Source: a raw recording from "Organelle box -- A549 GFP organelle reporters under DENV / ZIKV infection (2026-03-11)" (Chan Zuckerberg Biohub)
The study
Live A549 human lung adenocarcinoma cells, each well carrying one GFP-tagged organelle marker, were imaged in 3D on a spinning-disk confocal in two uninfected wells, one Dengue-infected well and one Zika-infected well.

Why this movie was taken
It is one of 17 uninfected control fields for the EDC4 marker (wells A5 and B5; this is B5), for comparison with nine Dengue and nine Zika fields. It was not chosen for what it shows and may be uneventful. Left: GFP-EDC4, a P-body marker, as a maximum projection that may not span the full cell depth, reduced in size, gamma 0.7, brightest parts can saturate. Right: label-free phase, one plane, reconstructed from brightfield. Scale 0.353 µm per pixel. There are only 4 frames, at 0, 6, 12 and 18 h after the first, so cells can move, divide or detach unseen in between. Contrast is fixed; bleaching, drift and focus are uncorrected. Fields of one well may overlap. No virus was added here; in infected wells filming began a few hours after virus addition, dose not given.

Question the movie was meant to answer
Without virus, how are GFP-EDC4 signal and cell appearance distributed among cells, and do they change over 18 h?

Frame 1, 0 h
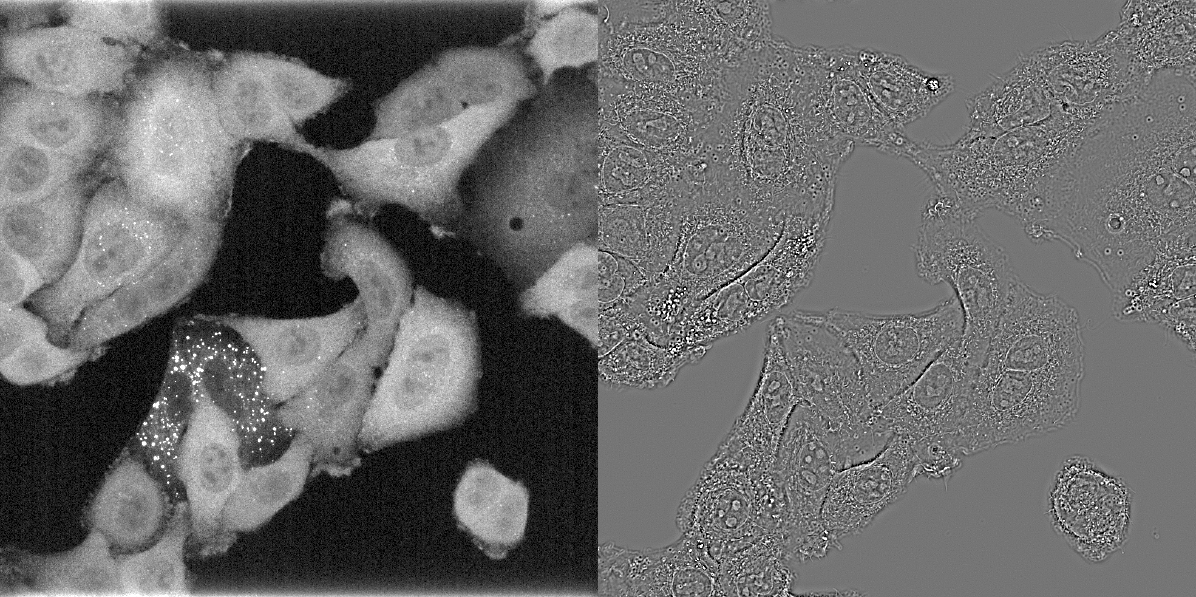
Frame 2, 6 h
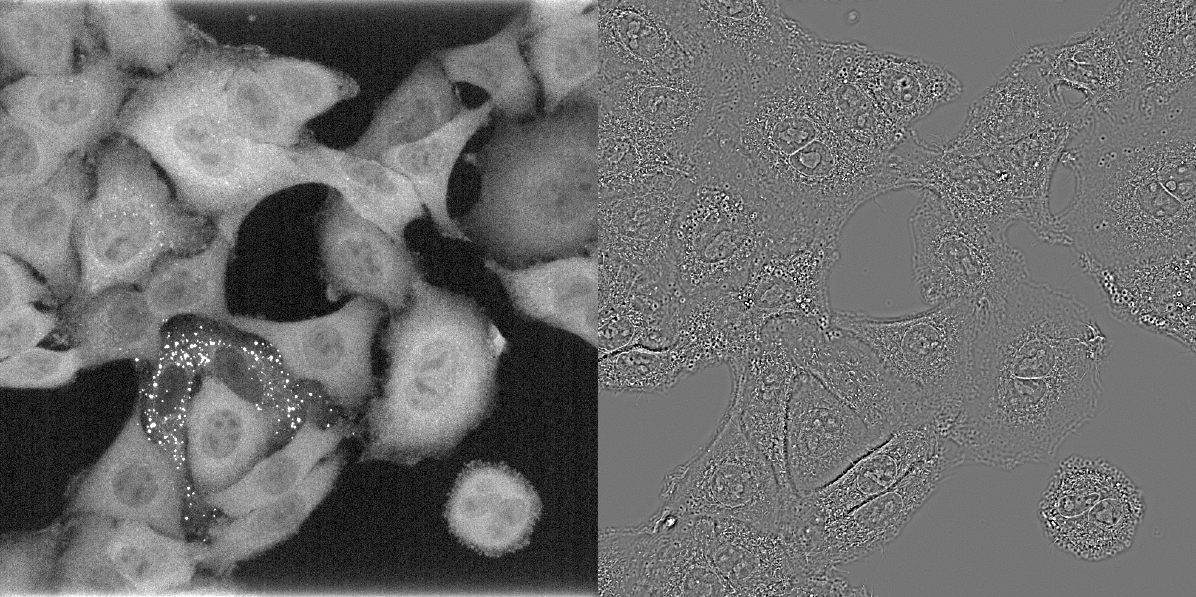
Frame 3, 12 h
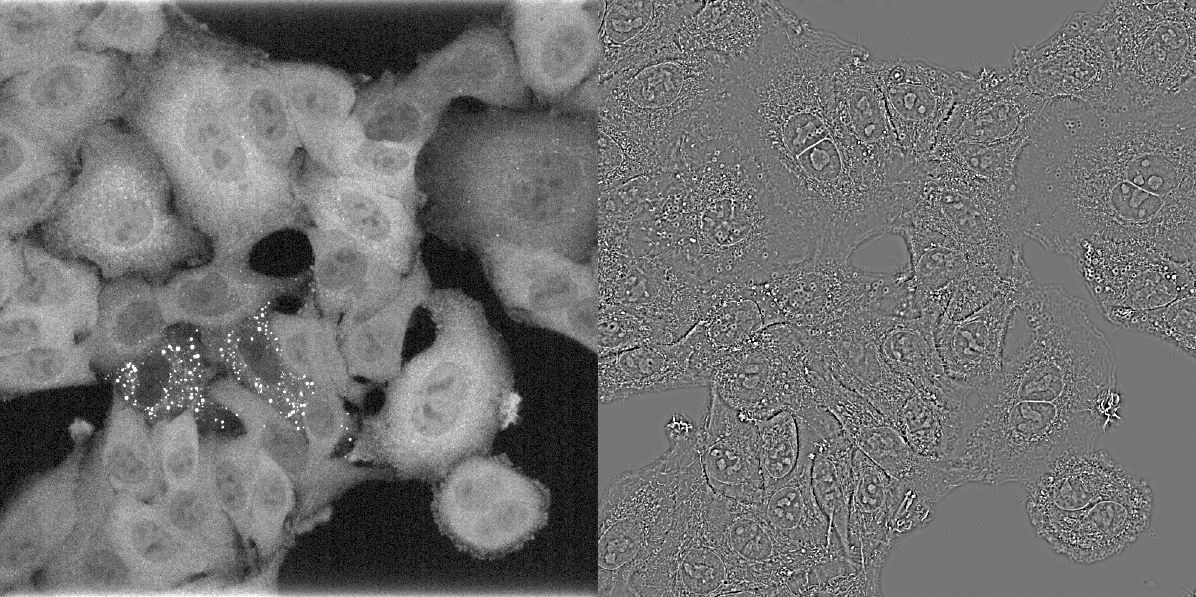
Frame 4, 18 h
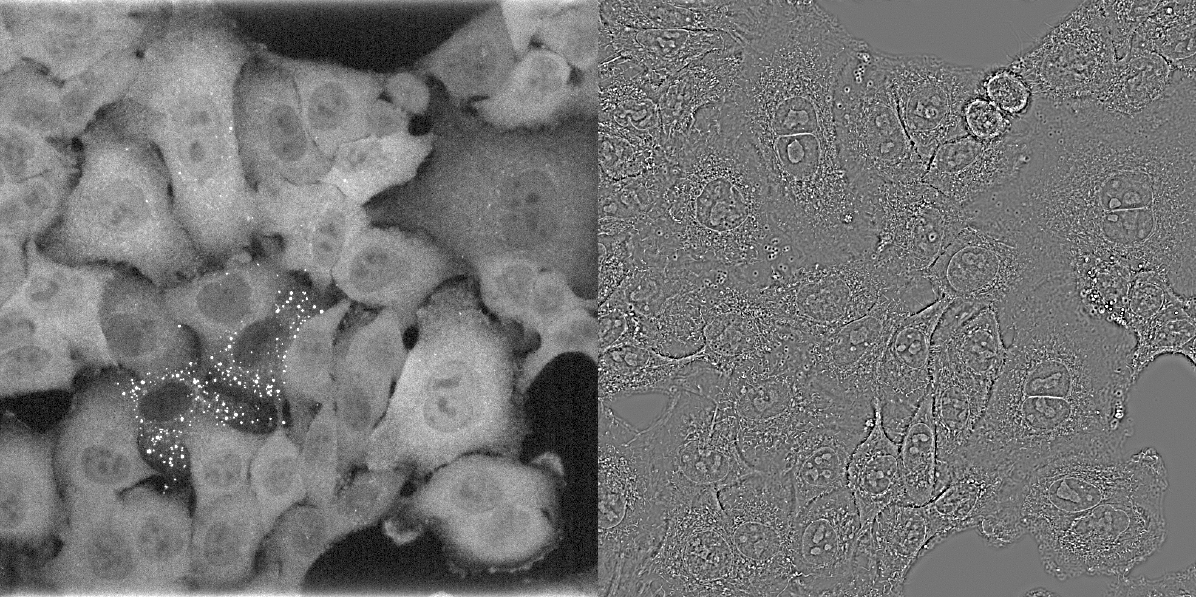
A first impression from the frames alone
A small group of cells keeps bright EDC4 condensates with dim cytosol and dark nuclei for 18 h, surrounded by diffuse cells. The frames show two nearly discrete patterns. The patch holds many bright puncta over cytoplasm dimmer than its neighbours, while touching cells have brighter diffuse signal and at most faint specks. The contrast survives shape change, migration, crowding and closure of the layer, so it tracks cell identity rather than position or density. The patch is not simply brighter overall. EDC4 is partitioned differently, as expected if only these cells carry intact tagged protein, or if a heritable RNA-metabolic state differs. The cause is inference.

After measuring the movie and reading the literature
Two cells with a different EDC4 reporter pattern
In one uninfected field of lung cancer cells that mostly glow evenly with the EDC4 marker, 2 of about 30 cells instead hold about a hundred bright dots between them over a dim cell body in all four pictures taken over 18 hours; a mixed population of marker-carrying cells is the likeliest cause, but that was not tested.

What cannot be settled comes first. The cause needs genotyping, a GFP/EDC4 blot, a second P-body marker and denser filming. None exists here, and the record does not say how cells were tagged or whether they are clonal.

EDC4 is a scaffold of P-bodies, cytoplasmic condensates of mRNA-decay and storage proteins. A working GFP-EDC4 reporter should give cytoplasmic dots and little nuclear signal. In this uninfected A549 field most cells instead glow evenly, nucleus included. Two adjacent cells of about 30 are the exception, in 4 of 4 frames.

That much is seen. The pair carries 102-122 bright puncta, against 6-14 in the whole remaining field. Its dilute signal is a third to a half of that around it. Its 8 nuclear readings (0.086-0.137) lie below all 35 hand-chosen readings from diffuse cells (0.195-0.523), although nucleus/cytoplasm ratios overlap. The pattern moves with the cells as the layer closes. Identity across 6 h gaps is inferred, and no division was filmed, so inheritance is untested.

Several results narrow the first reader's claim. Clipped dots leave total GFP uncertain: at 18 h, dots three times the display limit would erase the apparent deficit. Other cells have up to 12-15 bright puncta over bright cytosol, so only the full combination is nearly discrete. Projection mixes nucleus with overlying cytoplasm; it cannot produce the pattern in two moving cells alone.

None of 5 other movies, three uninfected, one Dengue and one Zika, shows such a cell: at most 17 bright puncta per cell-sized disc against 44-55.

The likeliest explanation is a mixed reporter population (inferred, about 65%): in these two cells the tag sits on functional EDC4, while in the diffuse cells measured much of the GFP is a smaller, nucleus-entering species. The best support is a brightness-matched comparison. Three cells in another uninfected field have cytoplasm about as dim as the patch, yet nucleus/cytoplasm ratios of 1.06-1.16 against 0.46-0.74. Dimness alone therefore does not make nuclei dark. The main rival, a different P-body state (about 20%), is real biology elsewhere but does not readily predict nuclear GFP.

The nearest paper opened is PMC9987799: GFP-EDC4 becomes diffuse when LSm14a is depleted. What is left as new is only the side-by-side, unperturbed, 18 h case in two cells. False-positive cells in knock-in pools are already described (PMC12346671). The useful message is a caution: in this marker, puncta counts may depend on a few unusual cells, and diffuse GFP may not report P-bodies.

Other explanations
1. Same reporter, different P-body state (dispersed in most cells, assembled in two): about 20%. For: full-length GFP-EDC4 spreads through the cytoplasm when P-bodies are lost after LSm14a depletion (PMC9987799); a kinase can change P-body number (PMC13615683); graded cells exist in uninfected2_8. Against: it does not readily predict nuclear GFP in diffuse cells; touching cells differ sharply for 18 h.
2. Expression level: diffuse cells make more GFP-EDC4 than P-bodies can absorb: about 10%. For: higher dilute signal in the ring. Against: 10 dim cells chosen in other fields have 0-7 bright puncta within 45 px and none has a dark nucleus (0.181-0.311). The automatic dim-area test (0-4.3 bright spots per 1000 µm² elsewhere, 9.6-12.3 in the main field) agrees but its masks include cell edges, so it is weak.
3. Puncta are not P-bodies (GFP aggregates, lysosomal or autofluorescent granules): about 5%. No co-stain. Against: no matching phase-dense granules and ordinary morphology. Autofluorescence is untested.
4. Imaging artefact: under 1% for the existence of the pattern. Projection and clipping can distort sizes of the differences, as stated.

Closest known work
Nearest: PMC9987799 (opened, passages). Same: full-length GFP-EDC4 either in cytoplasmic dots or spread through the cytoplasm. Differs: transfected HEp-2 cells, caused by LSm14a depletion, not spontaneous neighbours filmed over time. Left as new: only that both patterns sit side by side in one unperturbed A549 field for 18 h (2 cells).
PMC12346671 (opened, passages): random integration gives false-positive fluorescent cells in knock-in pools. Same kind of cause as proposed; other gene, cells and readout.
PMC11037917 (opened, passages): lentiviral delivery of the large split-mNeonGreen fragment gives a heterogeneous population. Relevant only if a split tag was used, which is unknown.
PMC13615683 (opened, passages): DYRK1B activity raises P-body number; supports the state rival.
PMC11098740 (opened, passages): clones in tagged pools are told apart by localization and intensity; no EDC4 or P-body passage found.

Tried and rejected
Focus, bleaching, drift, repeated frames, fixed scaling: rejected, since patch and neighbours share each image and frames differ (mean 28-30 grey levels). Failure to detect dots in brighter cytosol: rejected; injected spots of amplitude 0.3 are recovered at 95-99%, those of 0.2 at 67.5-75%, at the >0.1 threshold (three movies). Maximum projection, downsizing or excerpting: cannot create dots and dark nuclei only in two moving cells, but projection blurs nuclear readings, may miss puncta outside its depth, and clipping hides true puncta brightness. Averaging: none applied by me across frames. Nucleus/cytoplasm ratio as a clean separator: rejected, ranges overlap. Fading of faint puncta in the main movie: withdrawn, at noise. In other fields bright-spot density falls from 0 to 18 h in 4 of 5 but not in ZIKV_4; no cause claimed. Density or position: not supported, the pattern survives closure. Death or rounding: not seen. Viral effect: none added here.

